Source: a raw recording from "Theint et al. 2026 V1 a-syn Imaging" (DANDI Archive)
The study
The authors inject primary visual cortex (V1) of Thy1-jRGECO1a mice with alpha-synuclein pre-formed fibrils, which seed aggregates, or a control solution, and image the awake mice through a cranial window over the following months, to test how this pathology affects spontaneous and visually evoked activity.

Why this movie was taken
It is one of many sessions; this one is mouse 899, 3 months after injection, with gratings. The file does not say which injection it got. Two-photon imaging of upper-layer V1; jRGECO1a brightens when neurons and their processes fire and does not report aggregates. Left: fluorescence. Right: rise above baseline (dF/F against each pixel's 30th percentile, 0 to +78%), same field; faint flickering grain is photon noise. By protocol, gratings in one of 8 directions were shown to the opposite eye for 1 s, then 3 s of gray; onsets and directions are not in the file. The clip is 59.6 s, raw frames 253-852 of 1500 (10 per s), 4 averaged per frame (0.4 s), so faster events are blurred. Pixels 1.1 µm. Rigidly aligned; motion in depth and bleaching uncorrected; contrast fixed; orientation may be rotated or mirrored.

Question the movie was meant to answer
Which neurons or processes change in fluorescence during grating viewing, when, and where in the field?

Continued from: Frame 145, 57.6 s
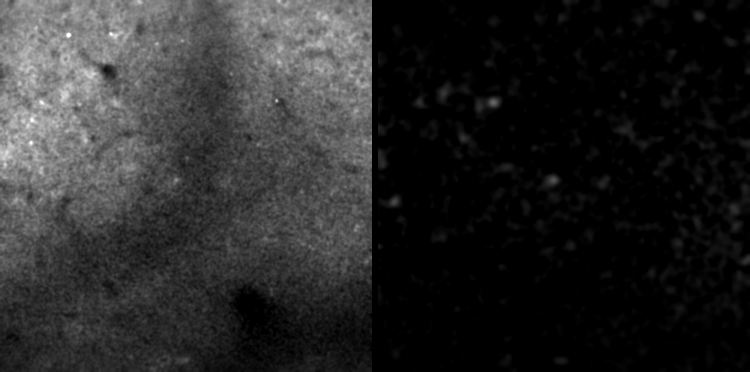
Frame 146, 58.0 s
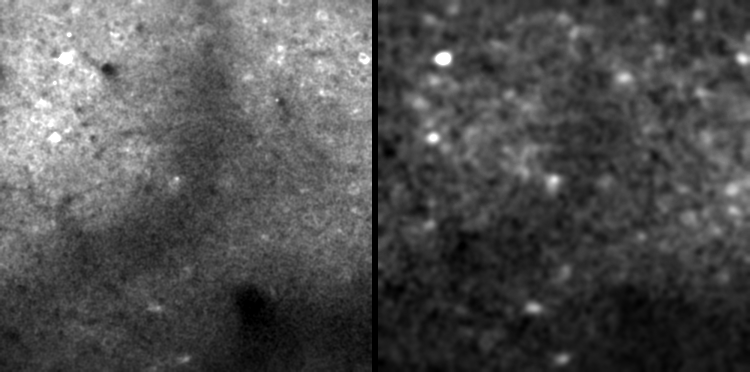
The local circuit jumps from near silence to field-wide activation within 0.4 s, at the onset the 4 s rhythm predicted. After the clear response at 46 s, the delayed one at 50 s and the weak one at 54 s, this favours a grating drive that persists but varies in strength, perhaps with direction or arousal, although true onsets are still unknown. Neuropil rises almost everywhere, least around the large dark vessel-like region, so many dendrites and axons probably share the input.

Recruitment is again scattered, but its first moment resembles the off-rhythm burst at 28.4 s more than the earlier on-rhythm ones. The two leading somata were both bright then, and one of the recurring edge pair is nearly silent, as then, while only its neighbour joins. A grating response and an arousal-like burst may therefore coincide, though this is a guess. Of the two spots already active at 57.6 s, one near the field centre strengthens in place, favouring real firing, while the other is lost.

Both leaders look like filled discs because their signal nears the top of the display range. Having been active before in the same places, they are real neurons rather than new arrivals in the focal plane.

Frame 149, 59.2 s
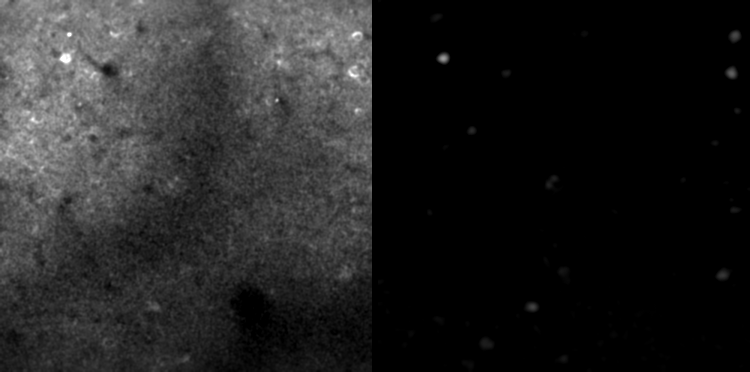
The local circuit sustains this on-rhythm activation for about a second, then falls silent as the clip nears its end. Neuropil has already more than halved by 58.4 s, holds at that level at 58.8 s and drops to its floor by 59.2 s. The total length fits input from a 1 s grating followed by calcium clearance. The tissue ends about 14% below its usual baseline, another dip like those near 52 and 56 s.

The active set shifts during the burst. At 58.8 s the cell just inside the pair's edge and another beyond the large dark vessel-like region are bright together, as they were at 26.4 s, 32 s or eight cycles earlier. So after a first moment shared with the off-rhythm burst, the neurons expected at this place in the sequence take over.

The two leading somata diverge. One stays at full brightness through 58.8 s and then dims in place; the other more than halves by 58.4 s, a drop the indicator can show within 0.4 s. At one edge, a soma bright at 58.0 s fades while a rimmed neighbour peaks at 58.8 s and now leaves a remnant, which suggests staggered firing of adjacent cells.

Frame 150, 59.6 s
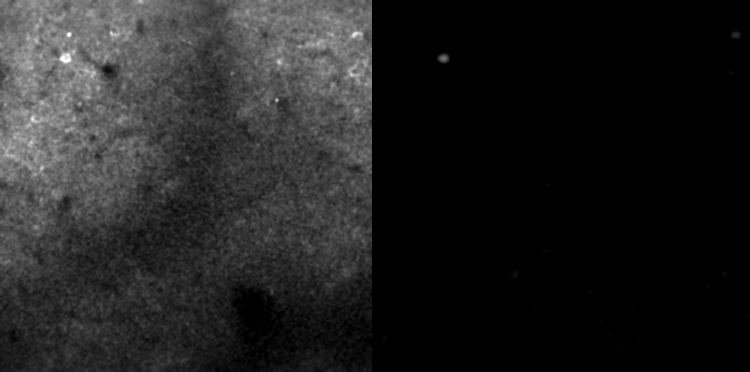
The local circuit finishes its on-rhythm activation and goes almost completely silent, with neuropil at its floor and only two somata still above baseline. This is the expected end of a burst, as spiking stops and calcium is cleared.

The brightest soma at 59.2 s dims in place, and its profile changes from a filled disc to a rim around a darker centre. Calcium falling in a neuron that is still in focus explains this, since a very bright soma hides its dark nucleus. One edge cell also fades in place, and its rimmed neighbour drops to baseline. Vessel profiles and fixed puncta stay visible, so the quiet probably reflects low calcium rather than a change of focus.

Overall, the clip shows activation of neuropil and scattered neurons on a 4 s rhythm, probably grating-driven, mixed with off-rhythm activity. Bursts four and eight cycles apart recruit the most similar sets of neurons, as expected if directions repeat in a fixed order and cells are orientation-selective. Without stimulus onsets or the injection identity, the preferred direction of any cell and an effect of alpha-synuclein cannot be established.

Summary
Visual input reaches V1 through retina and thalamus. When pyramidal neurons fire, calcium entry brightens jRGECO1a in their somata and in the pooled dendrites and axons of the neuropil. From a quiet start, the circuit alternated between near silence and shared activation. Bursts began at 2, 6, 10, 14, 18, 22, 26, 30, 34, 38, 42, 46 and 50 s, weakly near 54 s and strongly at 58 s, a 4 s rhythm that fits the grating cycle. The strongest, near 6, 14, 30, 46 and 58 s, rose within 0.4 s, lasted about a second and then fell as calcium cleared. The 50 s response built up late. A short burst at 28.4 s fell off the rhythm, and single neurons sometimes lit while the neuropil was quiet. Scattered sets of somata joined each burst, and similar sets came back 16 and 32 s later. Vessel profiles and inactive tissue stayed equally sharp apart from slight blur near 30.0 s, so movement in depth is not needed to explain most of these changes; the indicator loses half its signal in under 0.2 s (PMC6181368), fast enough for cells to vanish between frames.

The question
The movie answers this in good part. Neuropil brightens across most of the field, usually least around the large dark vessel-like region, while scattered somata rise well above it. At 14.0 s the leaders are one neuron in the vessel shadow and a distant rimmed one, and the same two lead again at 46.0 s. A pair at one edge joins most on-rhythm bursts but is silent in the off-rhythm one at 28.4 s, so it is a good candidate for visual drive. The same mouse, recorded later in front of a black screen, shows neither the 4 s rhythm nor the recurrence of cell sets; a second grating recording of this mouse shows both. Without onsets or directions, no preferred direction can be assigned, and the unknown injection prevents any conclusion about alpha-synuclein.

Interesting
1. The set of active cells depends on position in the stimulus sequence. Patterns correlate at 0.54 eight cycles apart and 0.49 four cycles apart, about 0.3 at odd gaps and below 0.2 at gaps of two, six or ten. This is what orientation-selective neurons would give if eight directions advanced by 45 degrees in a fixed order, since four steps reverse the direction but keep the orientation. The recurrence is certain; the order is an inference. Grating recordings from one other mouse (904) kept the 4 s rhythm without this recurrence. Stimulus logs would test it.

2. The 28.4 s burst was brief, off-rhythm and passed over the recurring edge pair, yet its leading cells returned with the 58.0 s burst. An arousal- or movement-related ensemble could add to grating responses. I am fairly sure the set differs, less sure of the cause. Running and pupil records would separate the two.

3. The tissue dropped about 15% below its baseline near 52.4, 56.0 and 59.6 s, while one fixed bright punctum dimmed by only 2 to 3%. That argues against bleaching or loss of light. Suppressed firing or absorption by widening vessels could cause it; confidence in the dip is high, in the cause low. A calcium-insensitive label imaged alongside would distinguish them.

